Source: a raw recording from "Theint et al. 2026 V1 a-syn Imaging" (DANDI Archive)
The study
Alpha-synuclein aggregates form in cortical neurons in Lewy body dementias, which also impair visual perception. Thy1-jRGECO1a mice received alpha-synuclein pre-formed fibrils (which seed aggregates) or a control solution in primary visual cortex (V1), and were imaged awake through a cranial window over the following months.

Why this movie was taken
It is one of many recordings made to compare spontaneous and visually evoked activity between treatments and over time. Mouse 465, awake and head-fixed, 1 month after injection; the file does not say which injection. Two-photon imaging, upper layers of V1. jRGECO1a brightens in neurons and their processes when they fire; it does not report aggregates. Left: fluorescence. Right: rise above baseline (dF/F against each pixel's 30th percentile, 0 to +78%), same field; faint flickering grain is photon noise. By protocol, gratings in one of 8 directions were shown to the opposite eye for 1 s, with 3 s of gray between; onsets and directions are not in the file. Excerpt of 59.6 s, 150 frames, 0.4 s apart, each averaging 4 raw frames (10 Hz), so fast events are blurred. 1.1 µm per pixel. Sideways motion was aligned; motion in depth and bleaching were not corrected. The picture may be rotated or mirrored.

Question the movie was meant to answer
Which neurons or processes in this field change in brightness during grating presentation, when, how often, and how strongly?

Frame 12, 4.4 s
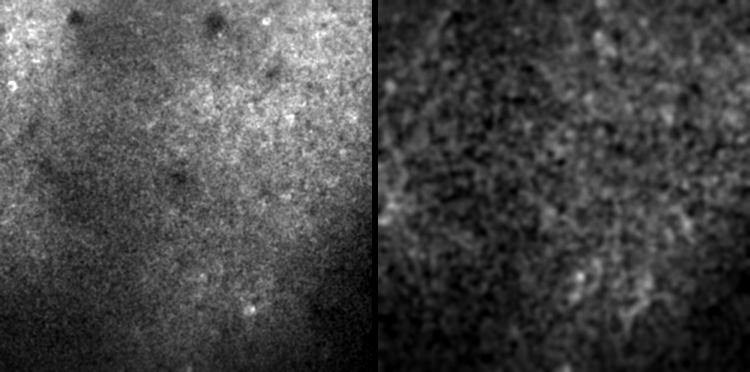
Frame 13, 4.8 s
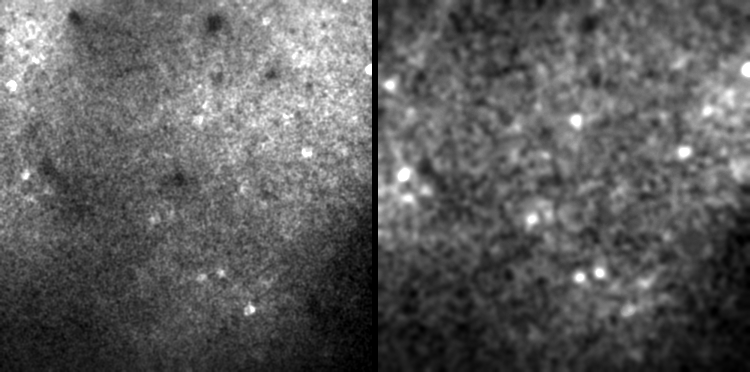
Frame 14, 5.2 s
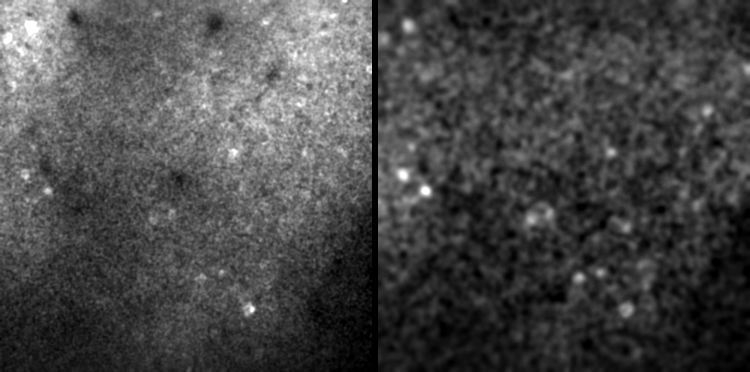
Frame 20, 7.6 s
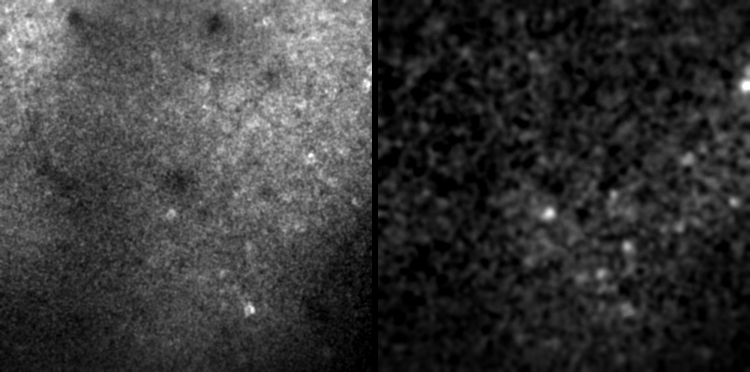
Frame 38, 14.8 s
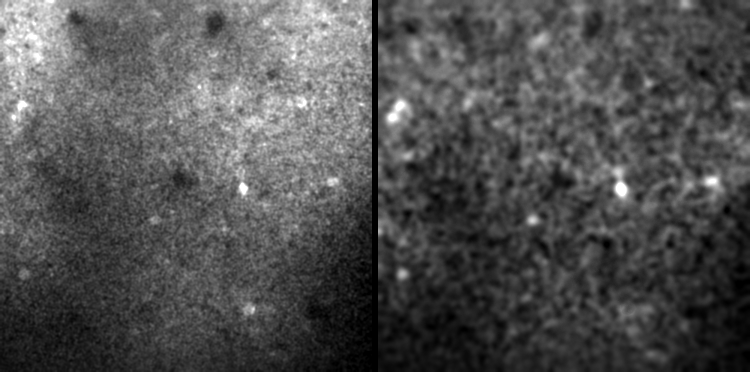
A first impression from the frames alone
A second broad neuropil rise often follows the presumed grating response about 1.6 s later. The notes treat waves off the 4 s series as unrelated to the gratings, but many recur at one delay. Taking the series as 2.8 s + 4k, rises at 4.4, 8.4, 20.4, 24.4 and 32.4 s lie 1.6 s after a member, as does 48.4 s; the one at 40.8 s is 2.0 s after. The 4.4-4.8 and 20.4 s rises exceed the rises before them. Other cycles (near 16.4, 28.4, 36.4 and 44.4 s) have none. If onsets fall shortly before the series times, as inferred, this delay lies in the gray interval, roughly half a second or more after offset. A delayed network rebound, an offset response that depends on direction, or arousal triggered by the stimulus could each do this, so these waves may not be purely spontaneous. Large waves at 37.6 and 41.6 s come later, at 2.8 s, so the delay is not fixed. These times were picked by eye after the event.

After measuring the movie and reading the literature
A second rise after gratings is not established
In one mouse the whole field brightens again about two seconds after 7 of 14 presumed gratings but dims or stays flat after the other 7, so there is no second response on average, and similar brightenings occur in the same mouse with no stimulus.

Whether gratings cause these late waves could not be tested directly: onset times, directions, pupil and running are absent, and only 40% of the recording was available.

The first reader proposed that a second whole-field brightening often follows the presumed grating response by about 1.6 s, perhaps as a rebound, an offset response or triggered arousal.

The individual rises are real. At 4.8 and 20.4 s the field brightens by 31% and 25%, more than at the primaries before them, with smaller rises near 8.4, 24.6, 32.6, 40.6 and 48.4 s. Match to the mean image does not drop and separate cells light up, so focus or motion jumps are unlikely. The series is real too: 4.00 s is the best period in 4 of 4 grating movies and 0 of 2 black-screen movies.

A second response is not established. Over 14 cycles the primary (+6 to +7%) gives way to a trough (-4.9%) and then to +0.7 and +0.3% (SE near 2.8), a return to the mean; 7 of 14 cycles are up and 7 down. Bump height is at chance (p=0.28). A sharper contrast gives p near 0.02 but 0.31 without the 4.8 and 20.4 s waves. In 0 of 3 other grating movies is the late level above the mean.

On a black screen the same mouse makes waves of similar size (median prominence 9.7% against 9.9%, upper quartile 15.7% against 18.5%) and spacing (median 2.0 against 1.6 s), which meets the reader's refutation criterion. Ongoing activity on top of a real grating response is therefore the best explanation, at about 62%. Stimulus-independent neuropil fluctuations are known in mouse V1 (PMC5519560).

Three measurements go against it. The spread across cycles at this delay (SD 10.0%) exceeds that in the same mouse's black-screen clip (at most 7.2%; Levene p=0.0017, chosen after the event). Late peaks occur in 9 of 14 cycles, against 2 to 8 of 14-15 pseudo-cycles in black. The 4.4 and 20.4 s waves, four cycles apart, have the most alike cell patterns in the clip. Some gating by the stimulus in this one clip is thus possible. A direction-dependent offset response is less so: if directions run in a fixed order of eight, as inferred from mice 307 and 595, the matching later cycles have no late wave, and late amplitude does not repeat (r=-0.06, n=6).

The nearest known result is a V1 reactivation 0.4-2 s after brief grating flashes, not evident in the field potential for flashes over 200 ms (PMC4537103). The source paper could not be read.

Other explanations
(a) Late gating or rebound of the network by the grating, about 29%. FOR: contrast p=0.016-0.025; excess spread, also against the same mouse's black clip; 9 of 14 late peaks; a known late V1 response to brief flashes. AGAINST: mean effect nil (7 of 14 up); 0 of 3 other grating movies; contrast lost without two waves; delay and statistic chosen after the event.
(b) Direction-dependent offset response, about 4%. FOR: the 4.4 and 20.4 s waves, 16.0 s (4 cycles) apart, have the most alike cell patterns of 10,296 frame-pair comparisons (r=0.26), and lag-4 similarity at +1.6 s has p=0.017. AGAINST: that effect is this one pair (mean -0.002 without it); no repeat at lag 8 (p=0.80); the matching later cycles have late levels of -13.6 and -0.1%. A fixed order of 8 directions is inferred: primary patterns repeat at 32 s in mice 307 (p<0.001) and 595 (p 0.001-0.004), not clearly here (0.066) or in 465 at 3 months (0.12).
(c) Arousal triggered by the grating, about 4%. Untestable here; late level is unrelated to pre-stimulus level (rho 0.26, p 0.39).
(d) Artefact of depth motion or gain, about 1%. The mean-image match does not fall and separate cells brighten, but motion in depth was not corrected.
PROCESSING: averaging 4 raw frames cannot make a 31% field-wide rise; it blurs delays to 0.4 s. The 4 s cycle is exactly 10 frames, so sampling phase is constant. Detrending does not change the fold. Excerpting 40% of the recording leaves 14 cycles and can make two chance waves look like a pattern.

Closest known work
PMC4537103 (opened, passages), Funayama 2015: nearest. In awake mouse V1 a 17-50 ms grating flash evokes an early response, then a global late depolarization at 0.4-2 s that is orientation selective. SAME: V1, awake, grating, late global reactivation after a dip. DIFFERS: brief flash; they failed to see evident late LFP activity for flashes over 200 ms, which argues against it for a 1 s grating. Left as new if rival (a) held: late variability without a mean response after a 1 s grating.
PMC5519560 (opened, passages): V1 neuropil responds to gratings and has strong stimulus-independent fluctuations coherent over at least 200 µm. SAME: field-wide neuropil fluctuation. DIFFERS: layer 2/3, OGB/GCaMP6s, 1.5 s gray; the passages read do not report a second wave.
PMC9376099 (abstract only): visually evoked 30-50 Hz and 3-6 Hz travelling waves; far faster.

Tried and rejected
Phase-randomised surrogates for the 4 s fold: invalid, since they keep power at that period; replaced by rotating cycles and by a period scan.
Focus change: no drop in mean-image match at the waves. Sharpness falls as brightness rises (r=-0.55), as expected from normalising noise by the mean; not followed up.
Late pattern resembles the same cycle's primary (r 0.04 against -0.03): probably closeness in time, since similarity falls with lag (0.015 at 1.6 s); not separated.
Late against primary amplitude: rho 0.45, p=0.11.
Cycles k and k+8: no repeat.
Rotation tests at ten phases of two black clips: contrast p down to 0.029, spread p no lower than 0.08, so the contrast is weak evidence but the spread is not matched.
307: nominal contrast p 0.039, a shoulder while recovering from a trough; the bump-height p of 0.017 there and 0.030 in 595 comes from the end of the cycle, not +1.6 s.

